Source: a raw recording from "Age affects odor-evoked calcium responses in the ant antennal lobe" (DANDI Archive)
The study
Clonal raider ants (Ooceraea biroi, clonal line B) express GCaMP6s in Orco-positive olfactory sensory neurons, whose axons end in antennal lobe glomeruli. Living ants about two weeks or two months old were given general odorants, alarm pheromones or paraffin oil solvent, to ask whether odour coding differs with age.

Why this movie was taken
It is one of many recordings across odours, concentrations (3% or 48%) and ages. Here a 16-day-old worker gets 48% ethylpyrazine, a general odorant, triggered from 2.4 to 7.4 s. Two-photon imaging of the right antennal lobe; up is lateral, right is anterior. Top row: mean of 4 planes 25-70 µm deep; bottom: mean of 4 planes 85-130 µm deep. Left: fluorescence, contrast fixed per row. Right: dF/F against the first 3 volumes (dark grey none, brighter a rise, black a fall). 40 volumes, 1.21 s apart, 0 to 47.18 s; pixels 0.385 µm. Only 8 of 33 planes are used, so some glomeruli are missed. Planes were aligned in x and y only: flicker or lobe-wide mottling can be depth motion, and slow dimming can be bleaching.

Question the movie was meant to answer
Does calcium in the sensory axons change around the odour pulse, and if so where, when and for how long?

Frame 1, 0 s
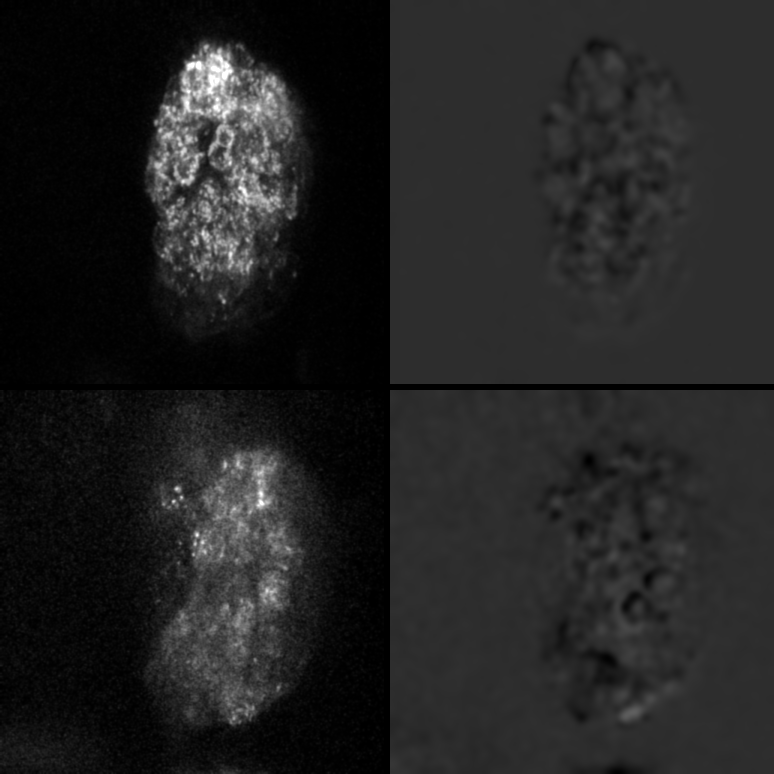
The ant's right antennal lobe is at rest, before any odour arrives. Olfactory sensory neurons in the antenna send their axons here. In Drosophila, neurons using the same odorant receptor converge on one glomerulus, where they synapse onto projection neurons, and ants, with 270 to 500 glomeruli in females, are thought to follow the same plan (PMC11160473); clonal raider ants, with about 500, lie at the upper end. When an odorant opens Orco-containing receptor channels, the neurons fire and calcium enters their terminals, so GCaMP6s brightens there. The signal reports sensory input, not the lobe's output, and it outlasts the calcium rise because the indicator decays slowly. From 2.4 s, ethylpyrazine will test which terminals this odour recruits and how long they stay active.

Resting GCaMP6s already shows the anatomy: in the shallow planes, axon terminals form granular tufts and bright rims around dimmer glomerular cores, and label thins toward the medial end. Deeper neuropil looks dimmer and softer, at least partly because tissue scatters light. No glomerulus stands out as a filled-in dF/F rise. The fine mottling, two dark-edged rings in the deep anterior half and a pale medial-anterior rim probably reflect slight tissue movement, since this volume is itself part of the baseline.

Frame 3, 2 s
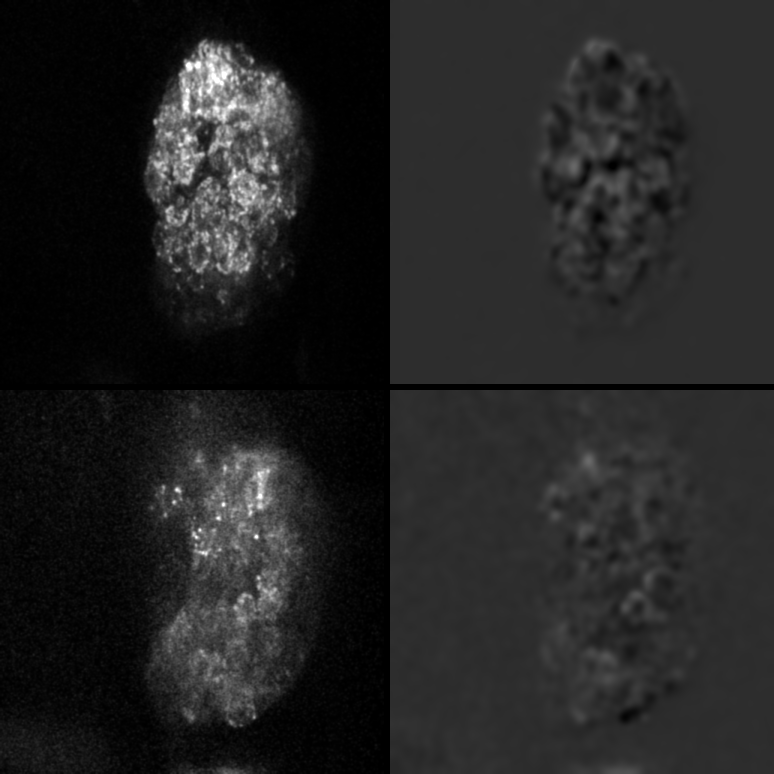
The sensory axons still show no recognisable odour response. Instead, the brain has probably shifted slightly in depth, bringing different glomeruli into the imaged planes. In the shallow planes, the pair of ringed glomeruli beside the central gap holds steady for the first second and then loses its sharp outline, while round, rimmed glomeruli come into view toward the medial half. Gains and losses are interleaved across the lobe, as expected from displaced terminals rather than calcium entering a particular receptor's axons. In a living ant, muscle activity or haemolymph pressure could move the brain this way.

The two deep anterior rings turn from dark to pale, supporting the movement reading: their rims enter focus, and three-volume averaging makes opposite deviations likely. The trigger falls at about this volume, so odour may barely have reached the antenna. Because this volume belongs to the baseline, any very early calcium rise would be partly subtracted.

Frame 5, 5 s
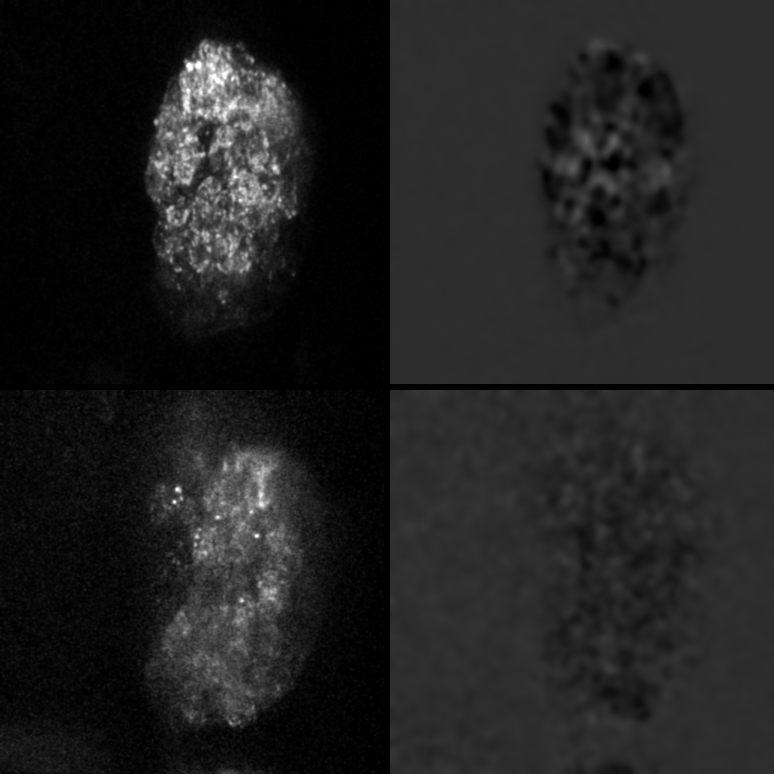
About 2.4 s after the odour trigger, the sensory axons still show no calcium rise confined to particular glomeruli. The brain has probably moved in depth again. The deep terminals keep their pale rings and tufts for about a second after the trigger, then lose them together as the deep dF/F falls to a faint, slightly dark mottle. Tissue outside the lobe, at its medial side, flips from pale to dark at the same time, which odour-driven axons would not explain.

In the shallow planes, the paler patches at mid-lobe largely overlap those present at the trigger, so they are weak evidence for a response, while dark patches spread around them. Odour could suppress spontaneous firing or recruit presynaptic inhibition, but such scattered losses fit displacement better, perhaps with some bleaching. Ethylpyrazine may be reaching the antenna late, or its receptor axons may end in unsampled planes; a weak response could also be hidden by this movement.

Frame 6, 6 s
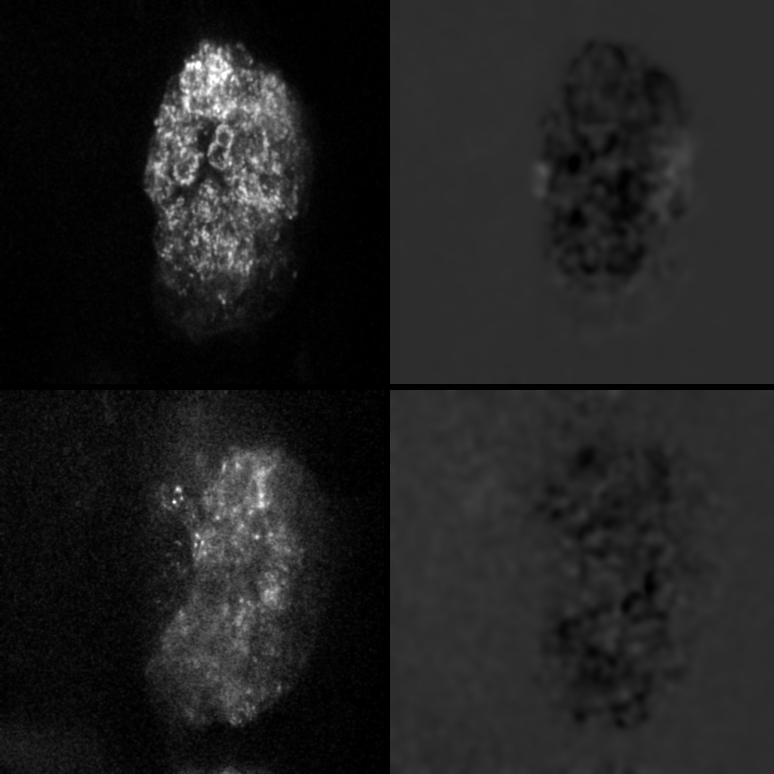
The first sensory axons are probably starting to respond, about 3.6 s after the trigger and while the pulse is still on. The lobe has moved back almost exactly to its starting depth: the ringed glomeruli beside the central gap regain sharp outlines, and the paler mid-lobe patches vanish, which confirms that those patches were displacement. Because the terminals are again where they were at rest, the two sites that now stand out in the shallow planes are hard to blame on movement.

One is a faint band of terminals along the anterior flank, about 14% brighter in GCaMP6s than before the odour; the other is a short strip on the posterior edge, about 26% brighter. The rest of the shallow lobe is about 9% dimmer, so lobe-wide brightening does not explain them. Calcium entering the terminals of one or a few glomeruli at each site fits best, although both lie at the border, where a small shift counts most.

The deep terminals show no focal rise. The fine, mostly dark mottle in both depth ranges probably combines residual displacement with some bleaching; suppression of spontaneous firing is possible, but the outlined texture does not favour it.

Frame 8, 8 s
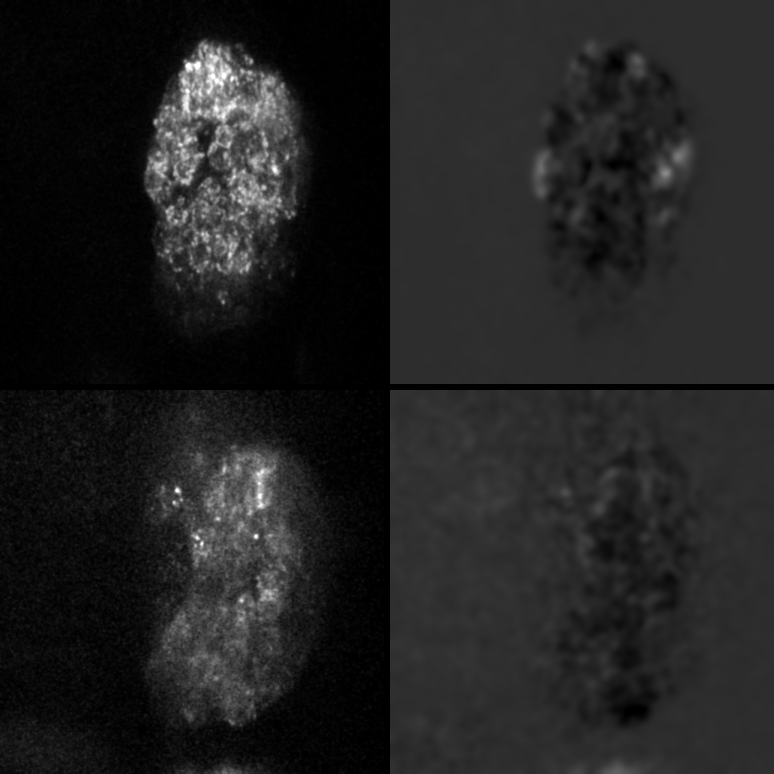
Sensory axon terminals on both flanks of the shallow lobe are now probably responding to ethylpyrazine. On the anterior flank, the faint band seen at 6 s strengthens over two volumes into a compact cluster of pale spots, about 33% above rest, and one terminal tuft brightens in the fluorescence itself. The posterior edge brightens in parallel, to about 54%. Calcium that builds up like this, and is still high about a second after the pulse ends, suits ongoing input to one or a few glomeruli at each site.

Movement now adds to the signal without explaining it all. The ringed glomeruli by the central gap lose their sharp outlines again while other rimmed glomeruli appear medially, and medial tissue outside the lobe turns pale. A shift that widened the lobe's cross-section could brighten both flanks, but both had begun to rise at 6 s, when the lobe sat at its resting depth.

The deep terminals show no clear focal rise, only dark mottle, a darker medial end and a faint arc at the lateral end. Dim, diffuse tissue posterior to the lobe has also brightened since about 6 s, by a quarter in the deep planes and about half in the shallow ones. Its source is unknown.

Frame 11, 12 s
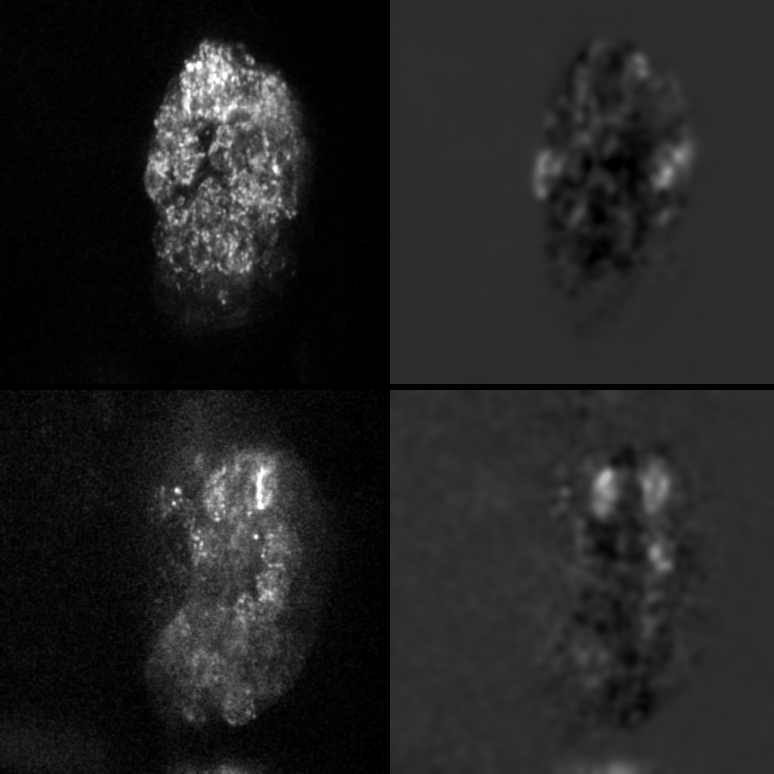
Sensory axons in at least two deep glomeruli at the lateral end of the lobe are now very probably responding, giving the clearest calcium rise so far. GCaMP6s brightens across two whole, glomerulus-sized ovals, by about 20 to 25% at about 10 s and 30 to 50% at 12 s, while a smaller site on the anterior side, medial to them, follows about a second later. The same terminals brighten in the fluorescence, and neighbouring neuropil does not, so a simple depth shift fits poorly.

The deep rise begins about 2 s after the nominal pulse ended and is still growing at 12 s. Slow indicator decay cannot explain growth, so calcium is probably still entering. Late delivery to the antenna cannot be the whole reason, because the shallow flank terminals began rising some 3 to 4 s earlier. The deep axons may need vapour to accumulate, or may be firing as the odour leaves: in flies, many sensory axon responses appear only after odour offset (PMC5960692).

In the shallow planes, the anterior cluster and the posterior edge both stay bright, at roughly 50% and 65% above rest, strengthening the case for responses at both sites. Dark mottle elsewhere still suggests displacement or bleaching more than inhibition.

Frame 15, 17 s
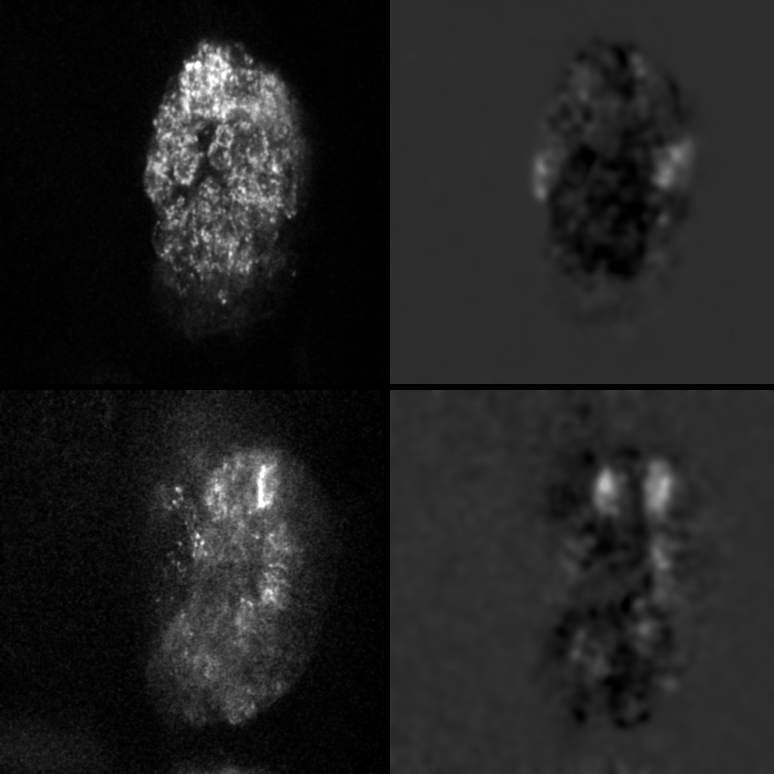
The sensory axons in the two deep lateral glomeruli have reached a plateau: calcium stays high in both until 17 s, almost 10 s after the nominal pulse ended. GCaMP6s decay alone would have dimmed them noticeably by now, so the axons are probably still firing, perhaps because odour lingers at the antenna, or their terminals are clearing calcium slowly.

The last volume offers a useful test. The brain seems to shift in depth again, since the ringed glomeruli by the shallow central gap sharpen and the pale tissue outside the lobe vanishes, yet both deep ovals stay bright. At 6 s, in a similar-looking position, they were absent, which makes displacement a poor explanation. The shallow anterior cluster and narrower posterior-edge signal also survive, strengthening both as responses.

The smaller deep anterior site weakens with the shift, and a medial-posterior patch that appeared from 13 s breaks up, so these remain uncertain. Deeper shallow darkening, mainly medial, probably combines displacement and bleaching; inhibition is unproven.

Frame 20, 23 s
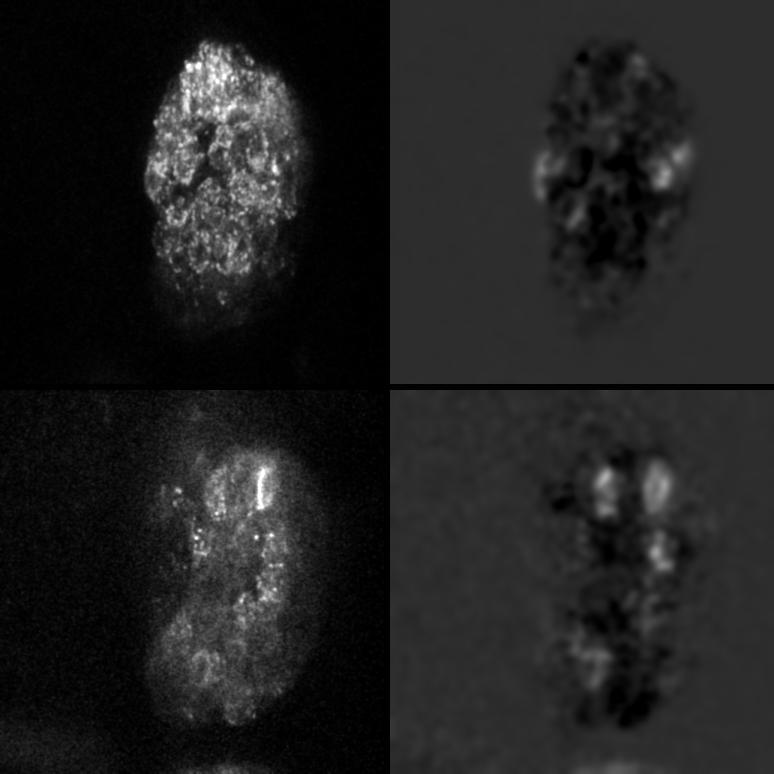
The sensory axons in the two deep lateral glomeruli are still holding calcium well above rest about 16 s after the nominal pulse ended, but both have begun a slow decline. The posterior oval falls faster, from about 45% above rest at 17 s to 33%, the anterior one only from 43% to 37%; the rest of the deep lobe dims by about 2%, so bleaching alone does not account for it. The anterior oval is now brighter at its rim than in its core, which could reflect terminals concentrated at the glomerular edge, or a slightly different depth.

The smaller anterior site, medial to them, now looks like a third responding glomerulus. It is compact by 18 s, while the shallow ringed pair is still sharp, and it persists after those rings blur from about 21 s. Surviving both positions makes the doubt at 17 s less warranted. The shallow anterior cluster and posterior-edge signal also persist.

The deep medial-posterior patch changes shape with the brain's shift and ends on a rimmed glomerulus coming into focus, so displacement probably explains part of it. At 18 to 19 s, however, near the resting depth, it remains above its level at 6 s while neighbouring neuropil is lower, so a weak response is not excluded. Lingering odour or slow calcium clearance remain possible causes of the long response.

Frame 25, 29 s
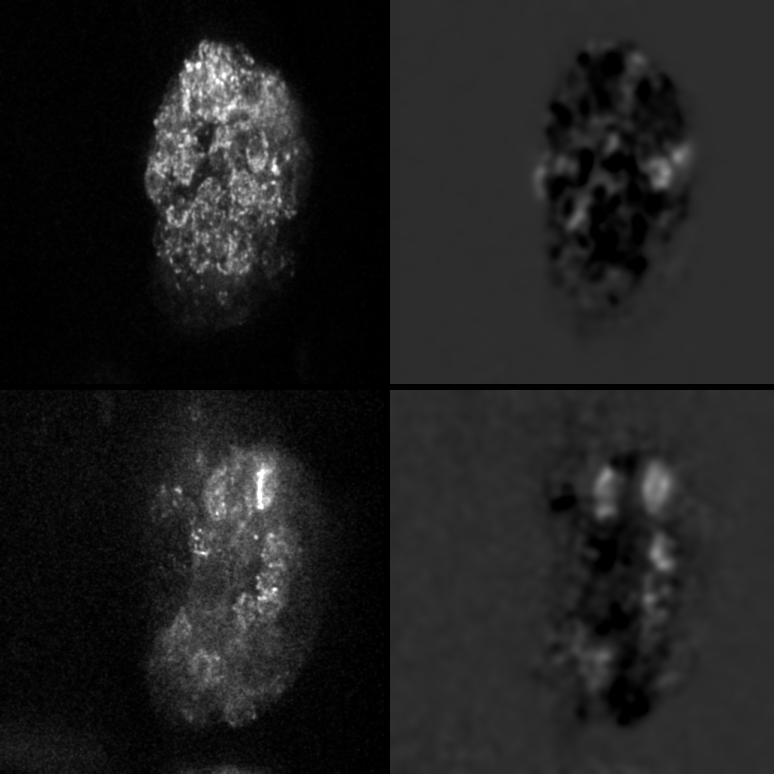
The sensory axons in the deep glomeruli remain active about 22 s after the nominal pulse ended, but their signals are diverging. The more posterior lateral oval dims, from about 33% to 27% above rest, while the anterior oval and the third site medial to it change little. Ethylpyrazine probably still lingers at the antenna: as its concentration falls, receptors with lower affinity would fall silent first. Different rates of calcium clearance, or a slight change of depth, could produce the same spread. Bleaching alone should not spare two neighbours so well.

In the shallow planes, the anterior cluster persists, but the posterior-edge signal fades, from nearly 60% to just under 40% above rest. Tissue outside the lobe also becomes less pale, so movement may account for part of that fall. The deep medial-posterior patch also weakens slightly, consistent with a partial contribution from displacement.

Shallow dark patches deepen and spread laterally, probably through slow drift and bleaching. Inhibition could contribute, but nothing here isolates it. Faint mottled paling below the third site is too irregular to call another response.

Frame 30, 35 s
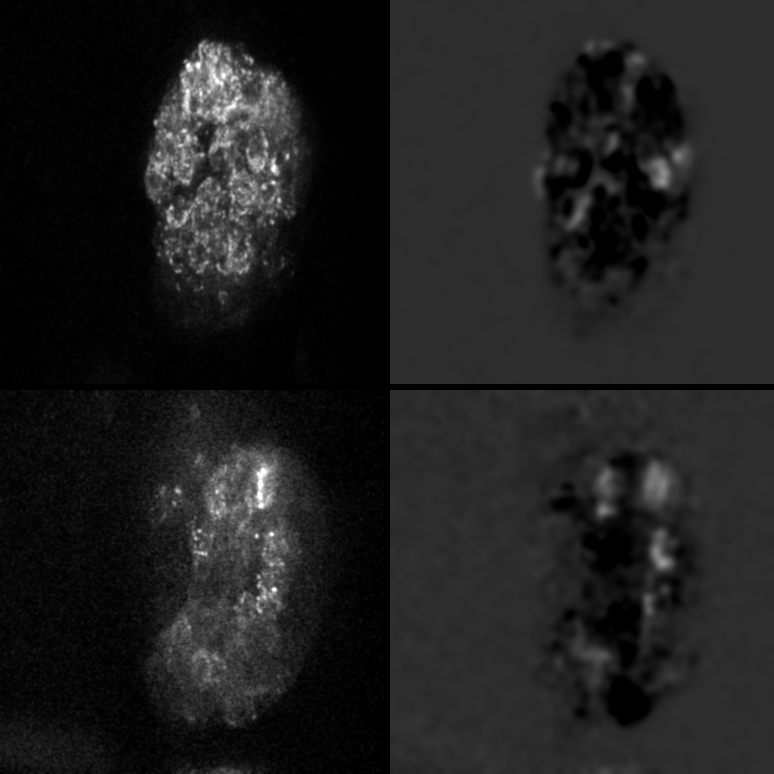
The sensory axons in both deep lateral glomeruli are slowly losing calcium signal, yet remain above rest almost 28 s after the nominal pulse ended. The anterior oval now dims too, to about 29% above rest, while the posterior one fades along its length to about 16% and keeps a brighter spot at its medial end. GCaMP6s decay is far too quick for this tail. Vapour slowly clearing from the antenna could sustain it, but so could the axons themselves: in flies, some sensory axons give prolonged responses even after sharply ended, measured odour pulses, although most positive responses there are over within about 20 s (PMC5960692). Slow calcium removal is another possibility.

The third site does not follow: it stays about as bright and contracts into a bent strip. Its new shape, with a thin pale line extending medially beside darkening tissue, suggests that slow depth drift is reshaping it.

The shallow anterior cluster persists but sinks slightly. Dark patches deepen in both depth ranges without an abrupt shift, fitting bleaching plus drift, which probably also exaggerates the ovals' decline.

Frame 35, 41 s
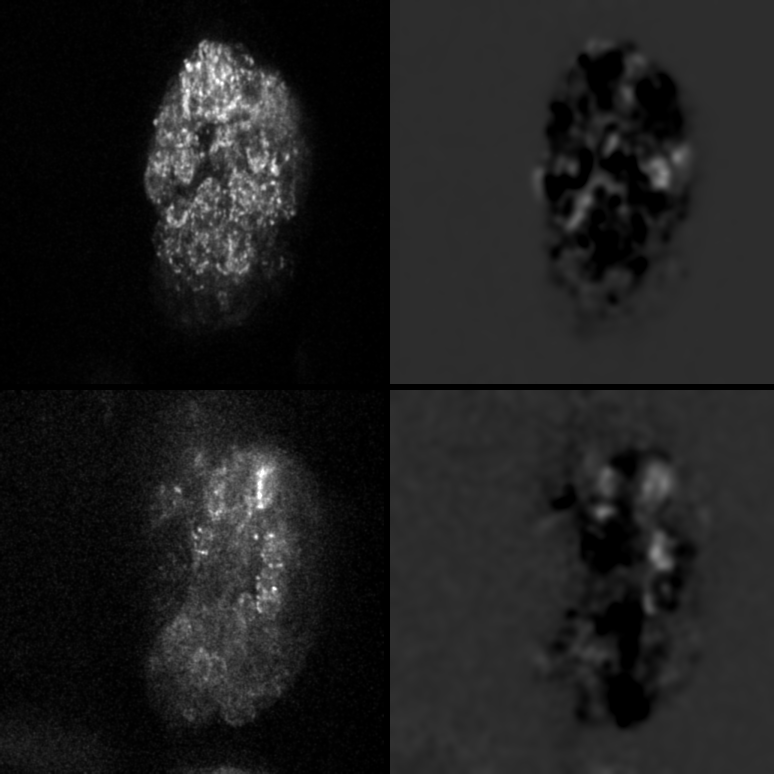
The sensory axons in both deep lateral glomeruli lose a good part of their remaining calcium signal in this interval, about 34 s after the nominal pulse ended, and no new glomerulus joins. The anterior oval sinks from about 29% to 21% above rest, and the posterior one from about 16% to 7%, while the rest of the deep lobe dims by only about 2%, so lobe-wide bleaching explains little of it. The brighter spot at the posterior oval's medial end thins to a small arc beside a dark patch, so local drift may add to that loss. The third site holds its level, while the thin line extending medially from it shortens, supporting the idea that depth drift is reshaping it.

The shallow anterior cluster stays nearly steady. Its persistence, alongside the anterior oval and third site, suggests that receptors still meet lingering odour, that these axons fire for a long time, or that terminals clear calcium unusually slowly; without a solvent control here, none can be confirmed. The deep medial-posterior patch fades into mottle, and the gradual darkening elsewhere still fits bleaching and drift better than inhibition.

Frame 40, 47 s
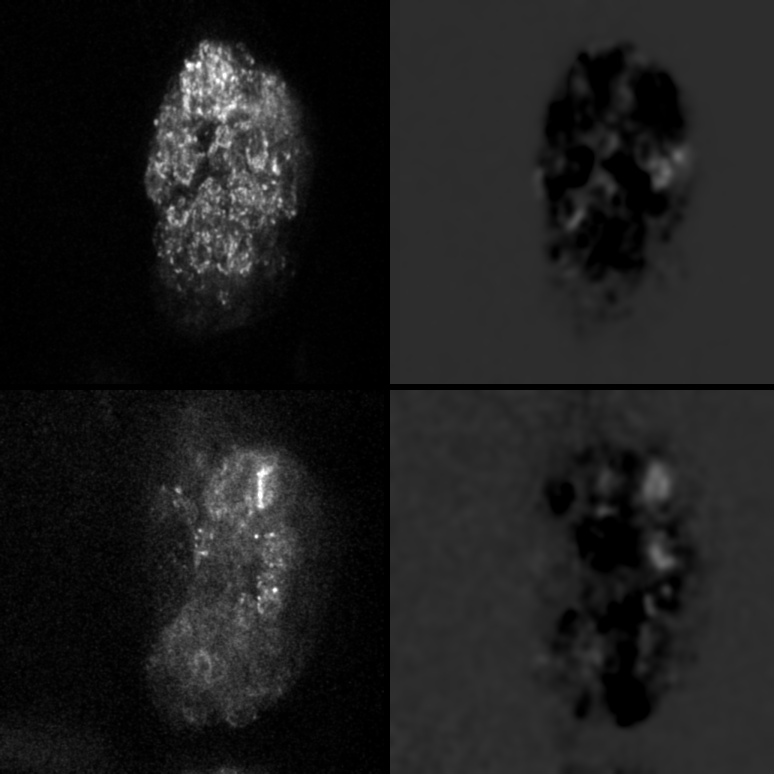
The sensory axons still hold raised calcium at two deep sites when the movie ends, almost 40 s after the nominal pulse. The brain provides one last test at about 46 s, when it shifts back toward its starting depth: a shallow glomerulus beside the central gap regains its ring, much of the shallow dF/F darkens, and a pale mid-lobe streak shrinks, so that streak was probably displacement. The anterior lateral oval and the bent third site both survive this at nearly 20% above rest, although the surrounding deep lobe has sunk about 22% below it.

The posterior lateral oval fades to a faint remnant. At 17 s, in a similar-looking position, it was as bright as the anterior one; now it is slightly below its resting level, though still above its dimmed surroundings. Its axons have probably lost much of their calcium signal, with drift and bleaching adding to the loss. The shallow anterior cluster dims with the shift but persists, while the posterior edge has nearly lost its signal.

Overall, ethylpyrazine probably recruits a few glomeruli in two waves, shallow flank terminals from about 6 s and deep ones from about 10 s, with long, unequal decays. Lingering odour and prolonged axonal responses both remain possible causes, and inhibition stays unproven.

